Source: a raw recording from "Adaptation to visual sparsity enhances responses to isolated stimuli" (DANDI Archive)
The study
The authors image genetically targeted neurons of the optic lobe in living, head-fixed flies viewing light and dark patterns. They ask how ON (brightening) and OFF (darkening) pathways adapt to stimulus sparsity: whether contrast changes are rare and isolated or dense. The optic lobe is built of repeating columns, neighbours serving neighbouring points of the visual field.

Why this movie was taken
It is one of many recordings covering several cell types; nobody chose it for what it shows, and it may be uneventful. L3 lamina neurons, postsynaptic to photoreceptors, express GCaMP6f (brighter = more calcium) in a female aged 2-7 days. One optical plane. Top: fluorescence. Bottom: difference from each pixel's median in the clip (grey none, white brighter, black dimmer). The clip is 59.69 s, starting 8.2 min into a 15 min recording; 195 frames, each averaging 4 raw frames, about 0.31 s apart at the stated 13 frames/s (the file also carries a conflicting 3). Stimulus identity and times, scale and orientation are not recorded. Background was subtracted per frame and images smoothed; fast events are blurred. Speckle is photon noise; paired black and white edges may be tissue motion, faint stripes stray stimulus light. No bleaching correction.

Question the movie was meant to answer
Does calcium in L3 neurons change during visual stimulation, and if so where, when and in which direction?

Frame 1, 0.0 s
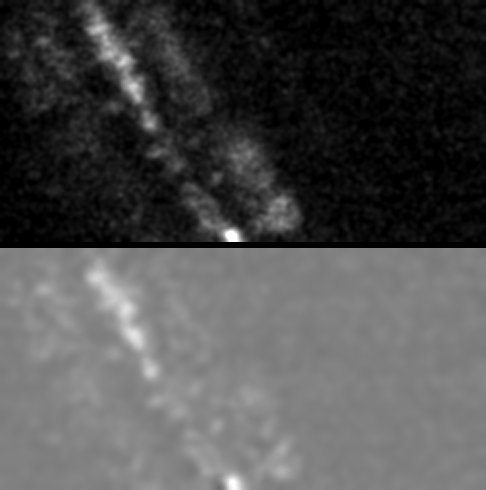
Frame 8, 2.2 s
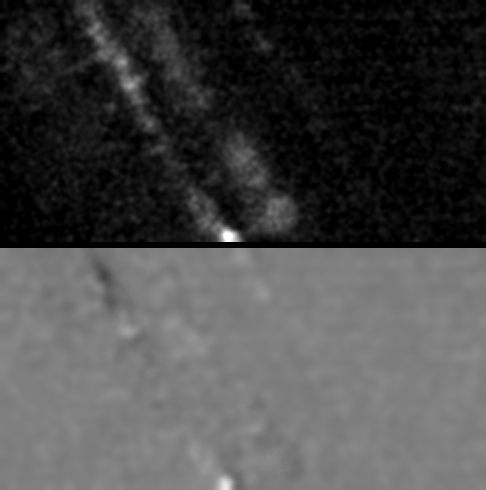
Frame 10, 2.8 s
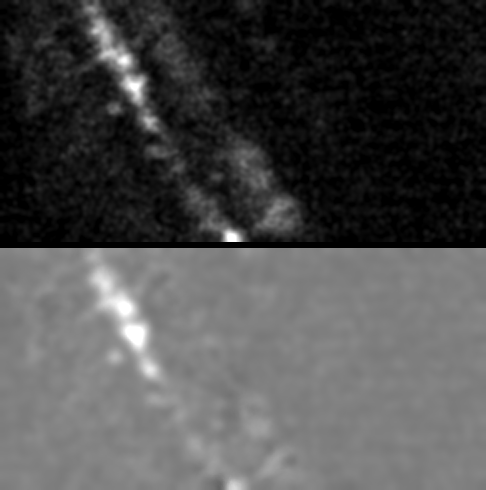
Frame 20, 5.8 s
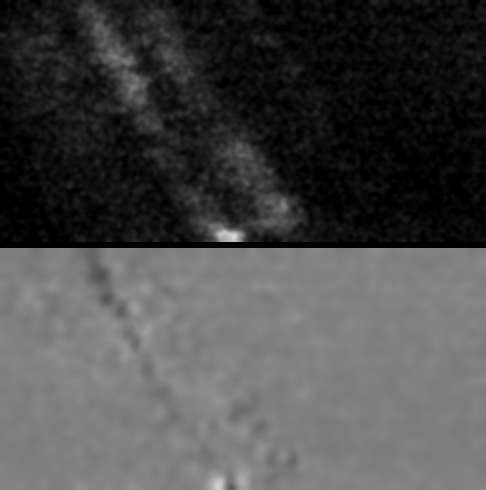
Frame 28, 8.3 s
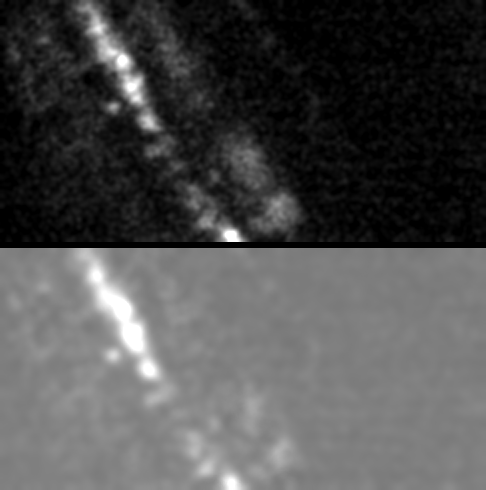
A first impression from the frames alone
L3 terminals switch near 27 s from frequent bursts to a low-calcium regime with occasional rises. Seen: until about 26.8 s the stretch is mostly above its clip median, with many surges. From 27.1 s (frame 89) it is mostly below, with one strong surge at 34.2 s and smaller rises later. The change takes about a step and is only partly reversed. The parallel band changes much less, so a field-wide brightness loss is a poor explanation. Inference: the stimulus may have changed from dense to sparse contrast, mean luminance may have risen so that histamine holds L3 hyperpolarized, or L3 may have adapted. Slow plane drift or preferential bleaching of the active terminals could add to it. The median is not a resting baseline, so the sign of the late regime relative to rest is unknown.

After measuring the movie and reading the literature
Fly L3 terminals drop abruptly, probably from stimulus
About 27 seconds into the clip, calcium in a row of a fly's L3 visual nerve endings more than halves within about a second and stays mostly low; a change in the displayed pattern is the likeliest cause, but no stimulus record exists to test it.

L3 neurons carry darkness signals from photoreceptors into the medulla. The claim that the clip switches because of a particular stimulus needs the stimulus log and further switches in the same recording. Neither was available, so the cause is untested.

What is seen is a fall in calcium signal in one fly. Mean fluorescence of the main terminal stretch is 301 units before frame 89 and 154 afterwards. It drops from 287 to 104 in about 1.2 s. All 8 of 8 bright spots along the row change at frame 89 or 90, and 19 of 27 spots in the whole field at frames 87-91. It is partly reversible: 349 at 34.2 s. The first reader's second point, that bursts become rarer, holds weakly. A fixed threshold gives 0.92 and 0.41 per second, but rises of at least 15% occur at 0.66 and 0.58, and of at least 40% at 0.48 and 0.27. The level changed more clearly than the rhythm.

Processing is unlikely to have produced the fall. Averaging four raw frames blurs fast events but cannot create a lasting step. Subtraction of a background near 11 units cannot remove 150 units from one layer. The excerpt does limit us: one minute of fifteen, in one optical plane, with the grey level of the lower panel set by this clip. Depth is the main concern. Movement grows from about the switch, image match falls, and the parallel band loses about a fifth of its brightness. Frames matched for band brightness still differ, 271 against 183, a smaller gap than the raw one, so part of the later loss may be shared or optical.

A stimulus change remains the likeliest cause, about 75%. Two other L3 flies respond together when their recording times overlap (r 0.81 at -0.23 s), and 1 of those 2 shows its own lasting fall. The decay here is as quick as or quicker than 6 of 6 others fitted. I first found that chosen transitions fit a 20 s timetable; tested on all 16 available lines, only 2 carry a large lasting step, and the most similar L3 fall lies 3.9 s off it. That evidence is therefore weak.

Dense giving way to sparse, a brighter mean and a gray pause are not separable. Sustained, luminance-set L3 calcium is published (PMC8967382), and sparsity was varied by design, although the source paper itself could not be read. Nothing new is established.

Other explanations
1. Higher mean luminance, gray or bright epoch (a version of stimulus change; about 30% of the total). For: L3 calcium is sustained and falls with luminance (PMC8967382, opened). Against: repeated later rises. Not separable without the log.
2. Adaptation or a change of the fly's state under an unchanged stimulus (about 14%). For: tissue movement rises from about the same time. Against: tau 0.33 s after 27 s of high activity. Behaviour was not recorded, so not tested.
3. Plane drift or motion (about 10% for the whole switch; likely contributes to late dips near 46 and 54 s). For: larger shifts, lower match score after frame 89, r 0.85 with that score (which itself depends on brightness), and band brightness also falls. Against: stretch sharpness 0.282 to 0.270 across the step and 0.269 to 0.272 overall; band-matched frames keep 271 against 183; still frames keep 303 against 178. No calcium-insensitive channel exists, so depth is not excluded.
4. Bleaching, display scaling or background subtraction (about 1%). Against: fall in about 1 s, recovery to 349 above the early median of 295, dark background 11.5 to 11.0, layer-specific loss. Bleaching may add to the slow late decline.

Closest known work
Nearest paper opened: PMC8967382. Same: L3 axon-terminal calcium holds sustained levels set by the stimulus, highest in the dark, with little adaptation. Differs: known 10 s luminance steps, not sparsity. Left as new here: nothing established; only the untested possibility that sparsity alone sets the sustained level.
PMC11450186 (opened, passages): L3 GCaMP6f responses to gratings and OFF edges at several luminances; no sparsity switch in the passages read.
Source study (abstract in record only): same dataset, sparse against dense stimuli.
PMC8371135 (search abstract only, not opened): ON information in OFF-pathway neurons Tm2, Tm9 and CT1; not L3.

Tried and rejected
Timetable of 20 s: suggestive for chosen events, not supported over all 16 lines. A 40 s version does not fit L5 and the main movie in phase. Burst frequency by fixed threshold: replaced by proportional prominence, which weakens it. Stray-light stripes as a stimulus readout: s.d. 5.5 to 6.2 without a clear step, and background subtraction limits the test; no positive control, so uninformative. AR(1) surrogates: 0 of 1000 matched the step R2, but they assume one noise model. First registration attempt failed on a library argument. My earlier by-eye statements about Mi1 and T4/T5 are withdrawn: their change points move with the region chosen.

